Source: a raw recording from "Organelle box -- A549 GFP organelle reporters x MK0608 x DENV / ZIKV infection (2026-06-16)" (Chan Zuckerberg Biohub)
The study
Live A549 human lung adenocarcinoma cells, each well with one GFP organelle marker and one mCherry virus reporter, are filmed uninfected or infected with dengue or Zika virus, with MK-0608 (an inhibitor of viral genome replication) or its solvent DMSO.

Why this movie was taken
It is one of 16 fields of the Zika plus DMSO condition; sister wells with this marker are uninfected with DMSO, uninfected with MK-0608 (30 µM) and Zika with MK-0608. Fields of one well may overlap and are not independent replicates. Top left: GFP-SEC61B (endoplasmic reticulum), a maximum projection that may not span the whole cell depth. Top right: label-free phase, one plane. Bottom left: mCherry pAL17, a ZIKV translocation sensor; from general knowledge, not the record, such sensors are ER-anchored and enter the nucleus once the viral protease cuts them. Bottom right: merge, GFP green, mCherry magenta. Four frames, 0, 6, 12 and 18 h after the first; filming began a few hours after virus addition, dose not given. 0.353 µm per pixel. Gamma 0.7, fixed contrast, bright parts can saturate; no bleaching, drift or focus correction. Cells can move, divide or detach unseen between frames.

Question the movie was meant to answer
Do the distribution of the sensor, the ER marker and the cells' appearance change over 18 h, and if so, when and in which cells?

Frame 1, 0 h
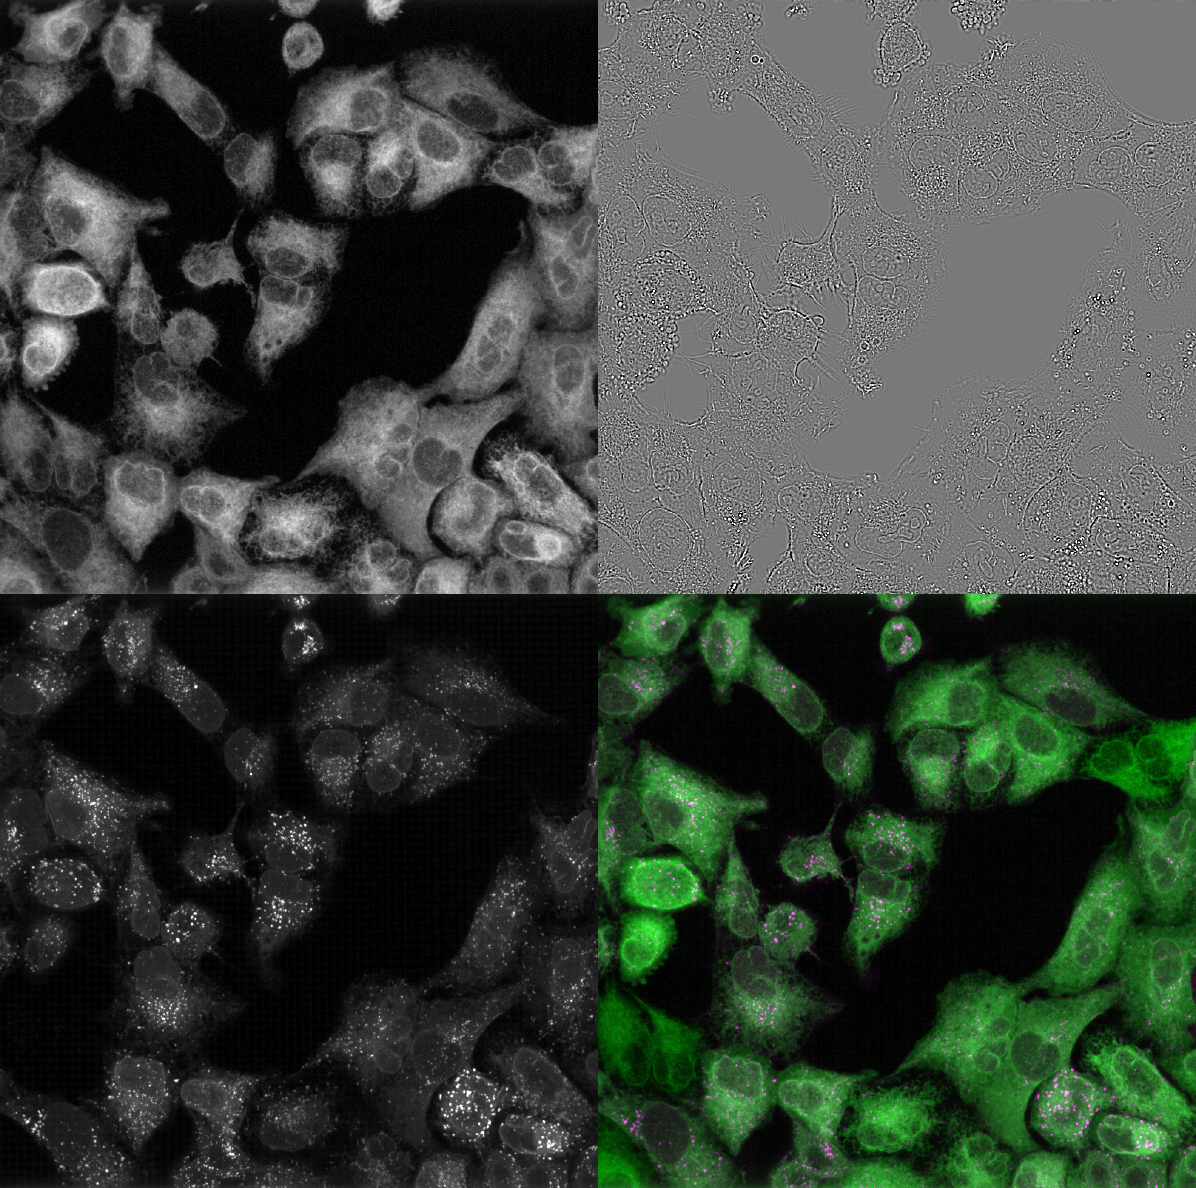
These A549 cells are being tested for when Zika virus takes over their endoplasmic reticulum (ER). SEC61B, part of the translocon that feeds new proteins into the ER, marks this continuous membrane, which includes the nuclear envelope. From other work, Zika translates its polyprotein on the ER, cuts it with NS2B-NS3 protease and folds the membrane into replication compartments, often gathered beside the nucleus. The sensor should stay on the ER until that protease frees its mCherry to enter the nucleus. DMSO does not block replication, so infection can proceed.

At this point most cells keep an ordinary ER: SEC61B rims the nuclei and spreads through the cytoplasm, resolving into a network at thin cell edges. The sensor lies faintly along the same membranes and nuclear rims, and in bright puncta that are probably lysosomes or aggregates, since mCherry resists degradation. No nucleus clearly outshines its cytoplasm, so there is no convincing protease readout yet, though early infection could be below detection. A few cells show almost no sensor and cannot report. Most cells are spread and attached; some are rounded, and a few have compact, bright ER, including one with a dense mass beside its nucleus. That could be early viral remodelling, but stress, cell thickness or high expression could also explain it.

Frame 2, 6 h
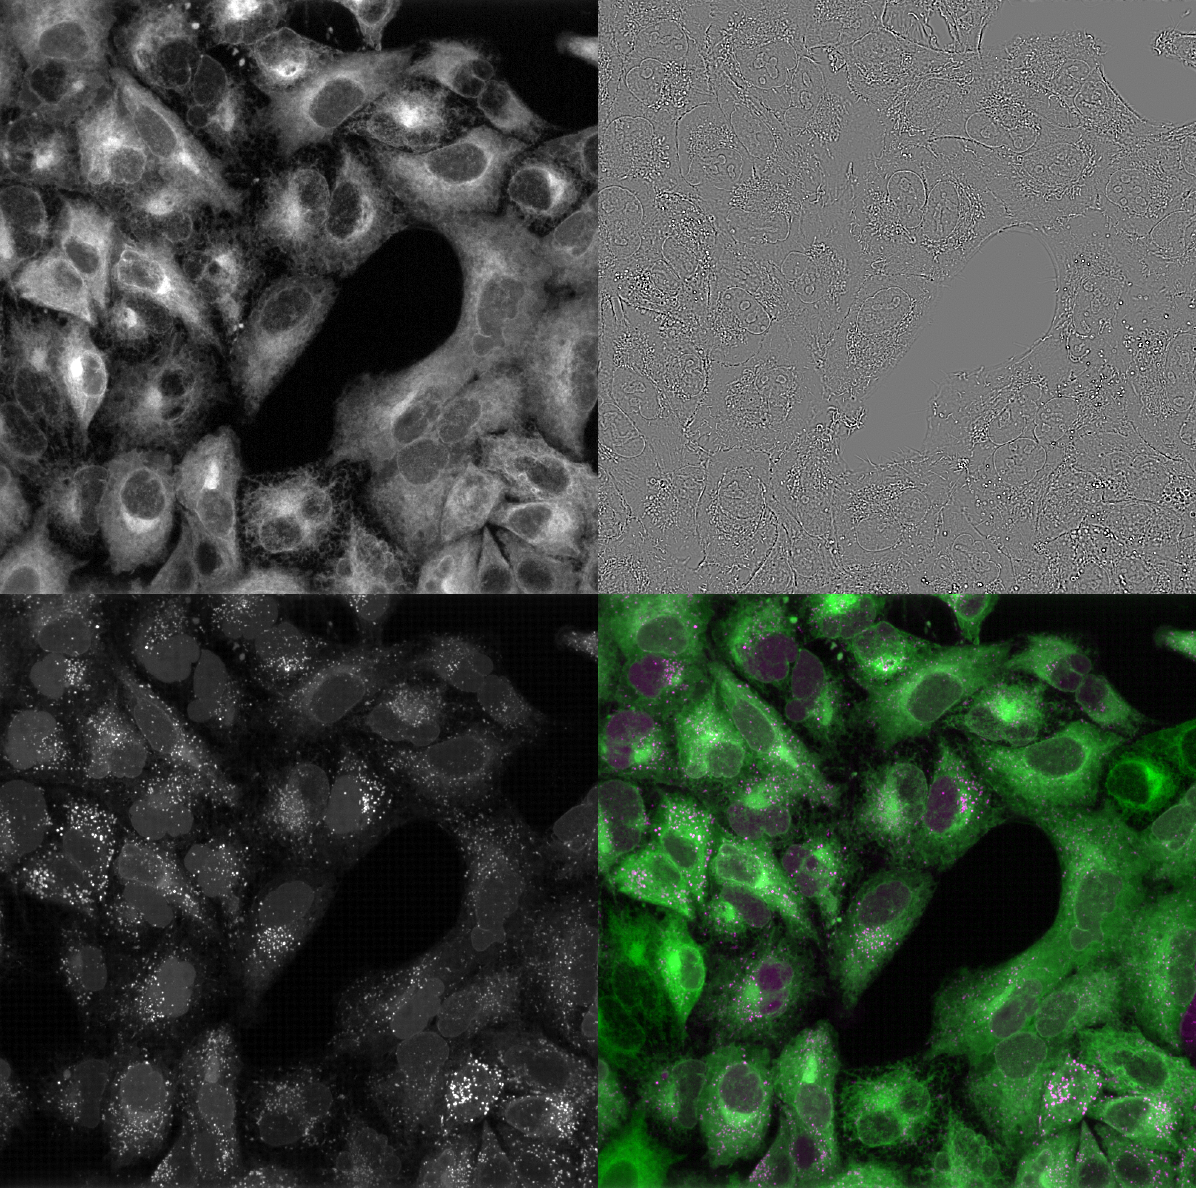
Zika infection is now visible mainly as ER reorganisation, while the protease readout is only beginning. SEC61B has gathered into dense masses or crescents beside many nuclei, leaving a sparser peripheral network. This fits the perinuclear ER clusters that hold viral proteins and double-stranded RNA in other Zika-infected cells (PMC10754076), though SEC61B cannot show replication vesicles themselves. Uninfected and MK-0608-treated fields at the same time have few or no such masses, so handling alone is an unlikely cause.

mCherry now fills roughly a dozen nuclei faintly, mostly in the crowded group left of the open gap, as expected if NS2B-NS3 has begun to cut the sensor. The change is small: the typical nucleus still only about matches its own cytoplasm, and very few clearly outshine it. Several cells, including one well above the gap, already have a bright ER mass beside a nucleus no brighter than its cytoplasm. In those cells ER gathering becomes visible before the sensor does, but cleavage could have started earlier, because freed mCherry needs time to build up over the uncut pool. A sensor-poor cell at the right edge also has an ER crescent, suggesting infection the sensor would miss; stress could do this too. The sensor puncta persist.

Cells have spread and moved into much of the open space, with fewer rounded, so early viral takeover has not caused widespread detachment.

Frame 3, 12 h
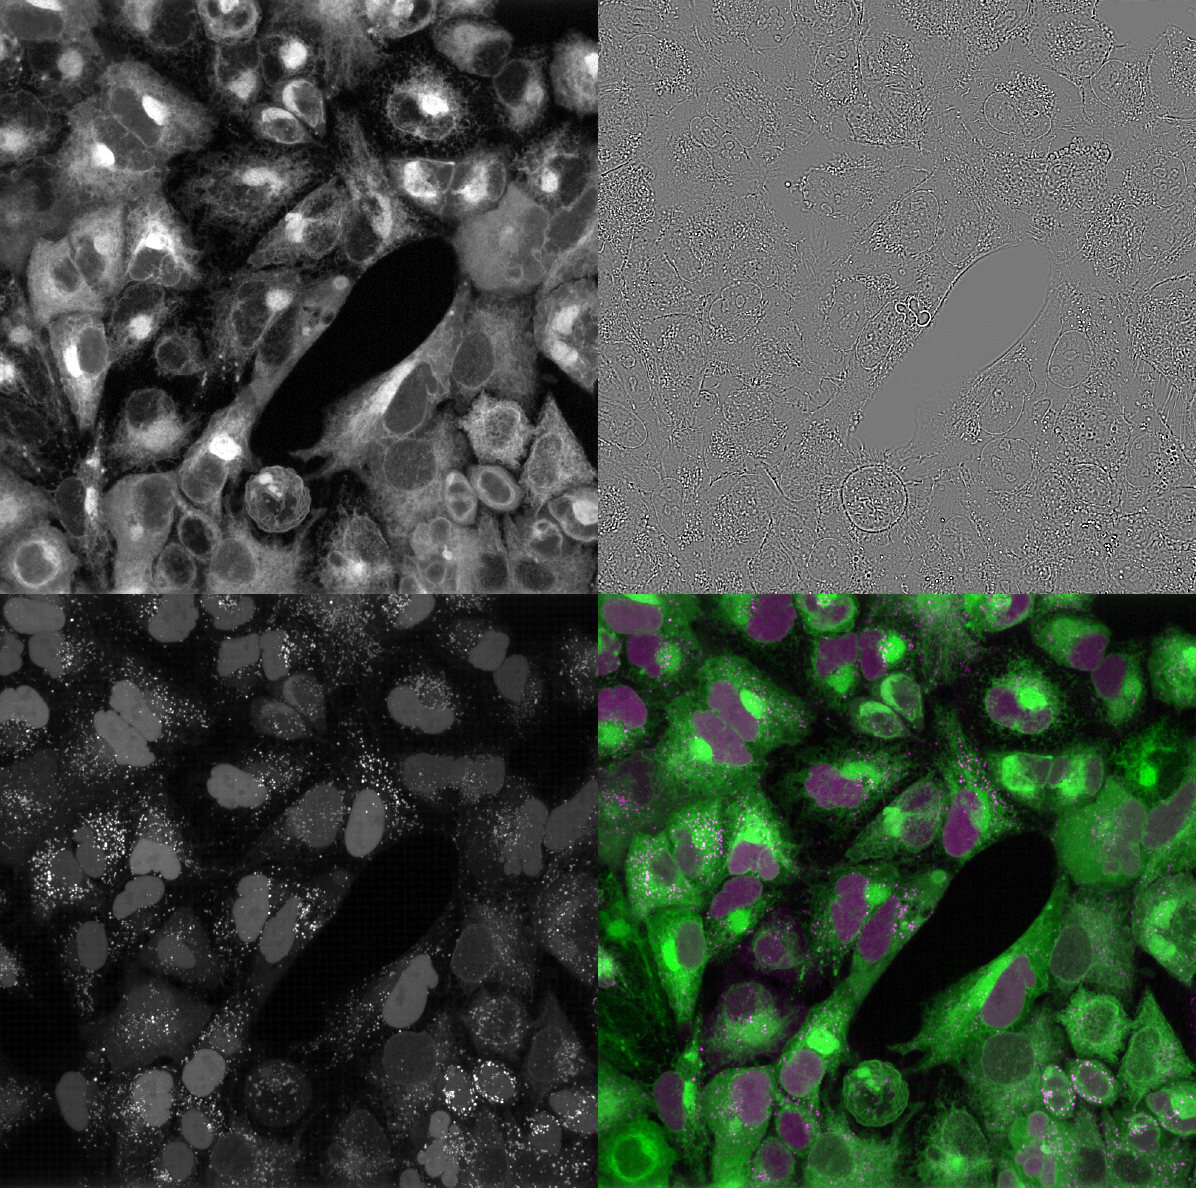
This is the interval in which most cells switch on the Zika protease readout, while their ER condenses further. About two-thirds of the nuclei now clearly outshine their cytoplasm, against fewer than one in ten at 6 h, and the typical nuclear mCherry signal has about doubled. They lie across the upper and left parts of the group and beside the gap. The cell above the gap that had an ER mass and a dim nucleus at 6 h probably now has a bright one, so its readout followed the visible ER change.

SEC61B has tightened from diffuse crescents into compact, partly saturated bodies against these nuclei, with sparse network left outside. Several nuclei curve around the body or look lobed. In Zika-infected A549 cells, replication vesicles and modified ER gather at the microtubule-organising centre inside a vimentin cage (PMC13288479), so such a body could press on or pull the nucleus, though some nuclei were already lobed at 0 h.

The sensor-poor cell at the right edge has turned its ER crescent into a dense ball while its nucleus stays dark, strengthening the case for infection the sensor misses. Conversely, several cells right of and below the gap keep an evenly spread ER and dim nuclei, so they are probably uninfected or at an earlier stage.

One cell below the gap has rounded up, from division, stress or death, with bright ER masses inside it. The puncta-rich pair stands where one puncta-rich cell stood at 6 h, so that cell has probably divided; another small pair is probably also recent daughters. Most cells remain attached, so ER takeover still precedes widespread loss.

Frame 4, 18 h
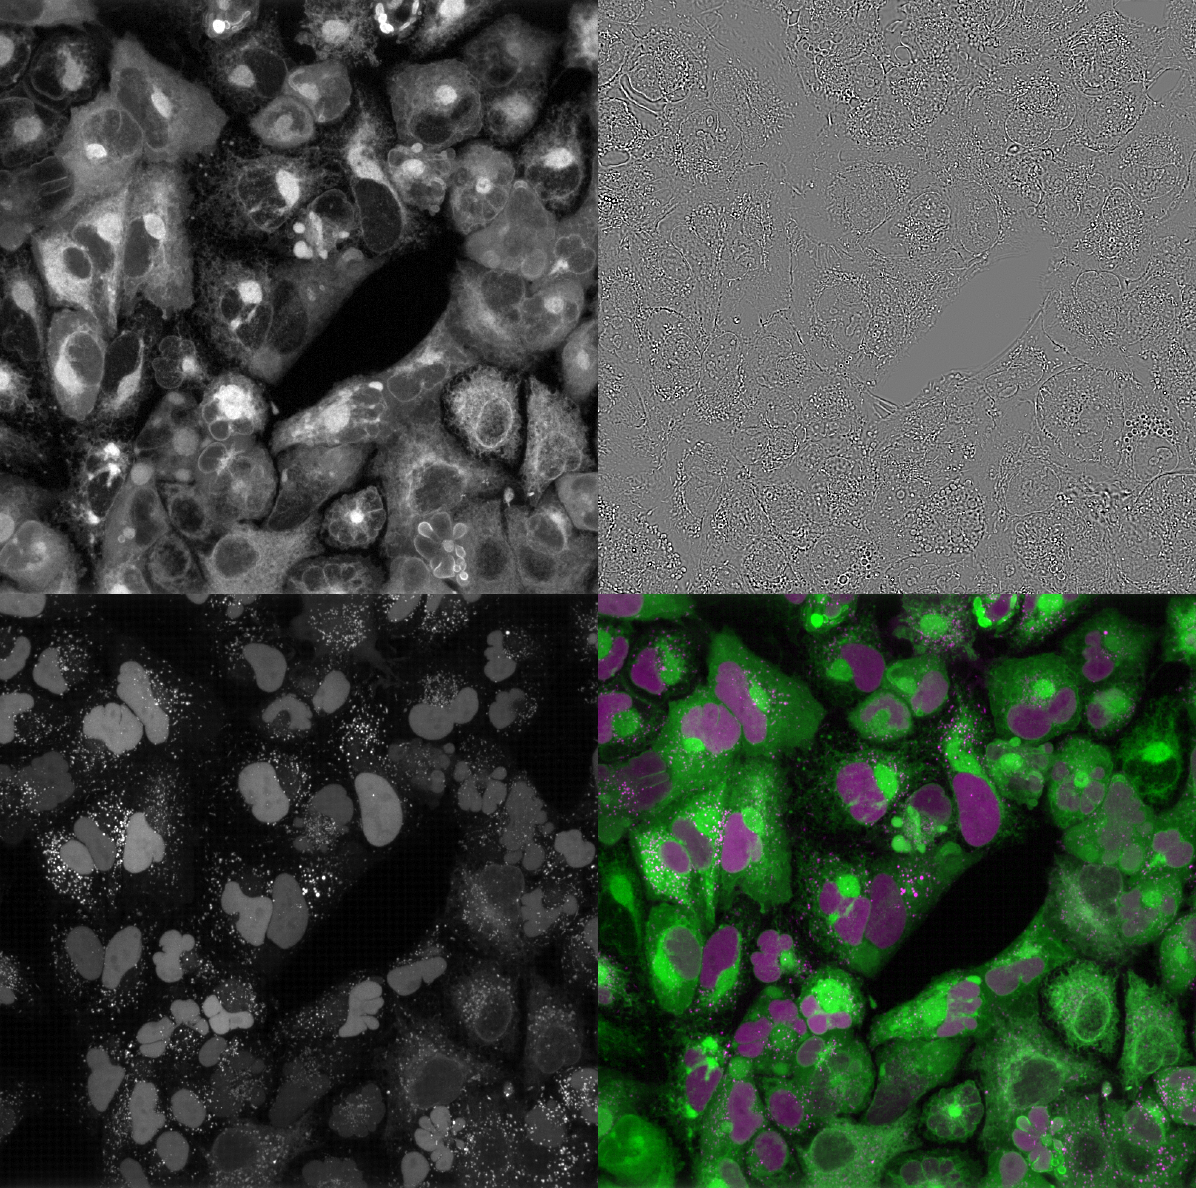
Many infected cells now have strongly deformed nuclei, and a few cells look damaged. Around compact SEC61B bodies, nuclei are split into lobes, some arranged like petals. SEC61B still outlines many lobes and mCherry stays inside them, so their envelopes seem largely intact, unlike the shrunken fragments of late apoptosis. Lobed and multiple nuclei also occur in uninfected A549 cells, so lobing alone is not a sign of infection; the arrangement around a dense ER body is what sets these cells apart. Forces centred on that body may pull or press on the envelope, though abnormal division could also make lobes, and no cytoskeletal marker is present to decide.

Freed mCherry keeps accumulating, mostly in nuclei that were already positive, so the typical nucleus is now nearly four times as bright as its cytoplasm. Cleavage has probably also reached further cells: the small pair above the gap had dim nuclei at 12 h and now has clear nuclear mCherry. Just above the gap, cells carry rounded, SEC61B-filled blebs, and two cells at the upper edge have collapsed part of their ER into very bright balls and folds, suggesting injury or early death. Several others have lost network detail to a diffuse haze, from ER breakdown or simply thickness.

Two neighbours at lower right keep a fine network and dim nuclei, so infection remains uneven. Cells still narrow the gap, from about 2,200 to 1,800 µm², and most stay attached; widespread loss has not occurred by 18 h.

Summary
Zika virus makes its proteins on the ER, and its protease should release mCherry from the ER-anchored sensor into the nucleus. At 0 h, SEC61B marks a mostly ordinary, spread ER in these A549 cells, and no nucleus clearly outshines its cytoplasm. By 6 h, SEC61B has gathered into perinuclear masses in many cells, while mCherry fills only some nuclei, and faintly. Between 6 and 12 h most nuclei become clearly mCherry-positive, and the masses tighten into compact bodies indenting many nuclei. By 18 h, nuclear mCherry is stronger, many nuclei are lobed around the ER body, and a few cells bleb or have collapsed, very bright ER. The ER bodies fit the perinuclear ER clusters that hold viral proteins and RNA in other Zika work (PMC10754076), though SEC61B cannot show those sites directly. Some cells keep a fine network and dim nuclei, so infection is uneven. Cells partly close the gap, and most remain attached.

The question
Yes, all three change. The sensor shifts faintly to some nuclei by 6 h and strongly in most cells between 6 and 12 h: nuclei at least half again as bright as their cytoplasm go from none of 25 at 0 h to 3 of 36 at 6 h and 27 of 39 at 12 h. The puncta persist, and uninfected cells have them too. SEC61B condenses earlier, visibly by 6 h, and is most compact at 12 to 18 h, mainly in cells with nuclear mCherry but also in a sensor-poor cell. Strongly lobed nuclei and blebs are clearest at 18 h, without widespread loss. One uninfected DMSO field and one uninfected MK-0608 field gained neither nuclear mCherry nor ER bodies over 18 h. Two fields of the Zika plus MK-0608 well showed both mainly at 18 h, so the inhibitor delayed the changes rather than abolishing them, which supports dependence on viral replication. The limits are one well per condition, six-hour gaps that prevent secure tracking of every cell, and a sensor that may lag behind cleavage, so the visible order of ER change and readout is not proof of the molecular order.

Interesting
1. Nuclei become petal-like around a central ER body (18 h). Microtubules or motors focused there may pull the envelope; failed division could also fragment nuclei, and uninfected A549 cells have some lobed nuclei. The shape is clear, the cause uncertain. Other work disagrees on the role of microtubules: in A549 cells, depolymerising them inhibited asymmetric clustering of replication vesicles (PMC13288479), whereas nocodazole did not stop Zika ER clusters moving and merging (PMC10754076). Minute-scale imaging with DNA and tubulin labels, plus nocodazole or dynein inhibition, would test this.

2. Two lower-right neighbours keep a networked ER and dim nuclei at 18 h beside altered cells. They may have escaped infection, be at an earlier stage, or be protected by interferon, which A549 cells make through RIG-I on Zika infection (PMC7349056). I am moderately sure they differ, but not why. Staining for viral RNA, NS3 and an interferon-induced protein, with and without JAK inhibition, would test this.

3. Two adjoining cells above the gap at 12 h both carry bright ER masses, where a single cell with a spread ER and a dim nucleus lay at 6 h. At 18 h one cell there blebs and its neighbour has a petal-like nucleus. They may be sisters that inherited infection and then diverged. Confidence is low, because no division was seen and identity rests on position. Frequent imaging with lineage tracking could test whether sisters match in sensor timing more than unrelated neighbours.

